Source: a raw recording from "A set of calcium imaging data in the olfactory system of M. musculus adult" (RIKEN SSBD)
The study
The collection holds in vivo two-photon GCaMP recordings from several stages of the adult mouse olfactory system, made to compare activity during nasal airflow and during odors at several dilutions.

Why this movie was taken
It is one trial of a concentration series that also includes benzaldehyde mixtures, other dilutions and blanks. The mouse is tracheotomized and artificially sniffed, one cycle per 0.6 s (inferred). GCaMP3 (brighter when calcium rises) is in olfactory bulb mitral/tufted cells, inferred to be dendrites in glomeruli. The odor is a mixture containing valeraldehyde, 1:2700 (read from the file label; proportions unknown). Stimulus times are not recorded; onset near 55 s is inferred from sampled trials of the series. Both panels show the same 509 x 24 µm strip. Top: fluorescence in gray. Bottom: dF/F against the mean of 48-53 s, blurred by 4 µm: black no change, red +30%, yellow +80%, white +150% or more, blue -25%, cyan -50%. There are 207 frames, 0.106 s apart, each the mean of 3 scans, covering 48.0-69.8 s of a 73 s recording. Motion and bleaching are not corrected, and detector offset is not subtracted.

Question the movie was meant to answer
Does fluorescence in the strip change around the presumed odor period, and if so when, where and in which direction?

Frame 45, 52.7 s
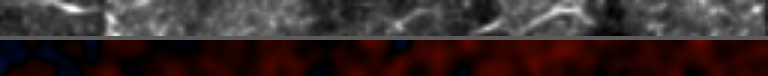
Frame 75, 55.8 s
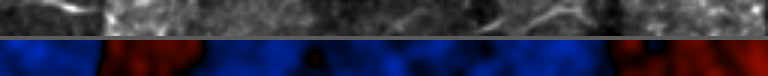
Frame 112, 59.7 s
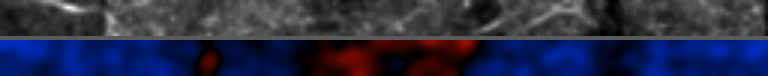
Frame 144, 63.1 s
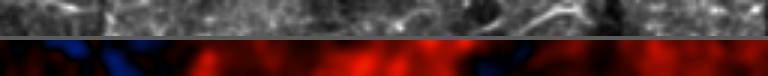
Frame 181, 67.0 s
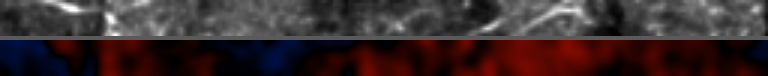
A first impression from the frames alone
Overshoot size does not follow suppression depth. Seen: the neuropil 75-125 µm inside the upright process sinks deepest and earliest (about 20% below at 55.5 s) but overshoots only modestly. The middle sinks less (about 9-14%) yet overshoots most (42-45%). The arched territory sinks about 18% and reaches about 23%. Inference: a simple rebound in proportion to prior suppression does not explain this. The overshoot may be a separate late excitatory drive, or glomeruli may differ in rebound currents or recurrent excitation.

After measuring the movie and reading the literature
Rebound size does not track prior dimming
In one mouse, three neighbouring patches of the olfactory bulb dimmed during an odor and brightened around its presumed end, and in all four odor trials examined the patch that dimmed most brightened least while the one that dimmed least brightened most.

The cause cannot be settled from these movies: valve times, varied odor durations, repeats and sensory-axon recordings of this strip are missing. What can be settled is whether the overshoot follows the dip in size.

During the presumed odor three neighbouring territories dim, and around its presumed end they brighten. The reader's mismatch is there, with one correction: the neuropil is first to bottom out (-16.5% at 55.5 s), but the arch goes deeper (-19.6%). The middle falls least (-10.5%) and overshoots most, +39% against +17% and +16%. Overshoot divided by dip, which is free of detector offset, is 3.8, 1.1 and 0.8 in middle, neuropil and arch, with no overlap among sub-blocks; the same order without overlap appears in 4 of 4 odor trials. It held in 180 of 180 choices of baseline, smoothing and position, and the depth order in 176 of 180. One blank shows no such sequence. The movie averages three scans and blurs the lower panel, but I measured the gray panel over whole territories, and averaging cannot reorder them. Motion is sub-pixel and fine structure is preserved.

A single proportional rebound shared by these three territories is therefore rejected for this mouse. Several results narrow the claim. The arch overshoot is inside blank noise in one trial of four. Adding two smaller territories gives rank correlations of -0.3 to -0.6, not significant with five points, so there is no strict inverse rule. Within territories, deeper dips go with larger overshoots in 12 of 12 cases, 7 with p<0.05; dilution by background could give this too. The dip also measures suppression poorly: the middle dips least yet loses the largest fraction of its sniff-locked signal in 4 of 4 trials. That fraction does not predict rebound either, since the arch loses more than the neuropil and overshoots less.

A late excitatory drive is untested. The neuropil reaches or passes baseline before the presumed offset, up to +9%, but the middle does so barely, and the steepest rises fall at 60.9-61.6 s in 12 of 12 territory-trials, which points to an offset-locked event. Overshoot duration cannot be tied to dose because it also follows trial order.

Variable rebound after odor inhibition is known in juxtaglomerular neurons (PMC3578271), and opposed ON and OFF responses in mitral/tufted glomeruli (PMC13066794). What is left as new is the rank mismatch between neighbouring territories, in one mouse. The source paper was not available.

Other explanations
1. Delayed excitation that starts during the odor and overlaps suppression (about 30% as main cause).
For: the neuropil is at or above baseline before the presumed offset in 4 of 4 (+0.6, +2.2, +5.2, +8.8% at 59.3-60.55 s; the first two lie inside blank noise) and its sniff phase is delayed by 39-66 degrees during odor in 4 of 4.
Against: the middle, which overshoots most, is near baseline then (+0.8, -1.7, -0.3, +3.3%), and the steepest rises of all three territories fall at 60.9-61.6 s in 12 of 12 territory-trials, near the time odor-excited regions start to fall. This points to an offset-locked event, but the offset itself is inferred.

2. Rebound proportional to the fraction of sniff-locked input lost (about 5% as sole cause).
For: the middle loses most and overshoots most in 4 of 4.
Against: arch and neuropil are in the wrong order in 4 of 4; left zone.

3. Shared proportional rebound distorted by offset or low F0 (under 3%). The ratio is offset-free and raw dF keeps the same order in 4 of 4.

4. Motion, focus, bleaching (under 5%). Lateral shift is at most 0.85 px in any odor movie; fine structure is preserved. Axial motion was only checked by this proxy. Blank drift of -10 to -20% late in neuropil and arch puts an error of several percent on single depths.

5. Receptor-level inhibition in sensory neurons with an off-response, inherited by the dendrites: not testable here and not excluded.

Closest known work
PMC3578271 (passages read), the nearest: in vivo juxtaglomerular neurons and glomerular regions. Odor-inhibited neurons resume firing at offset; 4 of 7 rebound beyond the prestimulus rate, with a magnitude varying between cells and between responses of one neuron. OFF cells were tied to offset by varying odor duration. Same: inhibition then rebound of variable size. Differs: interneuron spikes; depth not set against rebound between neighbouring territories.

PMC13066794 (passages read): mouse mitral/tufted glomerular dendrites and locust neurons; ON and OFF responses anticorrelated, rebound excitation after suppression mentioned, mixtures and concentration left open. Differs: population vectors; no depth-to-rebound relation per glomerulus in the passages read.

PMC8059884 (passages read): suppressed mitral/tufted calcium nearly always comes with suppressed glutamate input; relevant to mechanism. PMC7335155 (passages read): mixture antagonism in sensory neurons; no offset rebound in the passages read. PMC11908152 and PMC10957668 were opened with no match for the searched words. PMC5890244 was seen as an abstract only.

Left as new: the side-by-side rank mismatch between dip and overshoot in three territories, repeated in 4 of 4 trials of one mouse.

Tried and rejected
- Detector offset or low F0: rejected by the offset-free ratio and raw dF.
- Lateral motion and focus: sub-pixel shifts (largest 0.85 px, valeraldehyde 1:900) and preserved fine structure.
- Analysis choices: 45 variants per trial; overshoot and ratio orders 180 of 180, depth order 176 of 180, the 4 failures all in benzaldehyde 1:2700.
- Chance or drift: the middle overshoot far exceeds the blank null in 4 of 4; the arch overshoot does so in 3 of 4.
- Fraction of sniff-locked signal lost as predictor: right for the middle, wrong for arch, neuropil and left zone.
- Strict inverse rule between dip and overshoot: not supported with five territories.
- Dose sets overshoot duration: withdrawn, confounded with trial order.
- Neuropil integral ratios: unstable, peak ratios preferred.
- The first tile script crashed and was rerun. Outputs of checks were cut off; the missing benzaldehyde 1:900 fractions and tile correlations were recomputed.

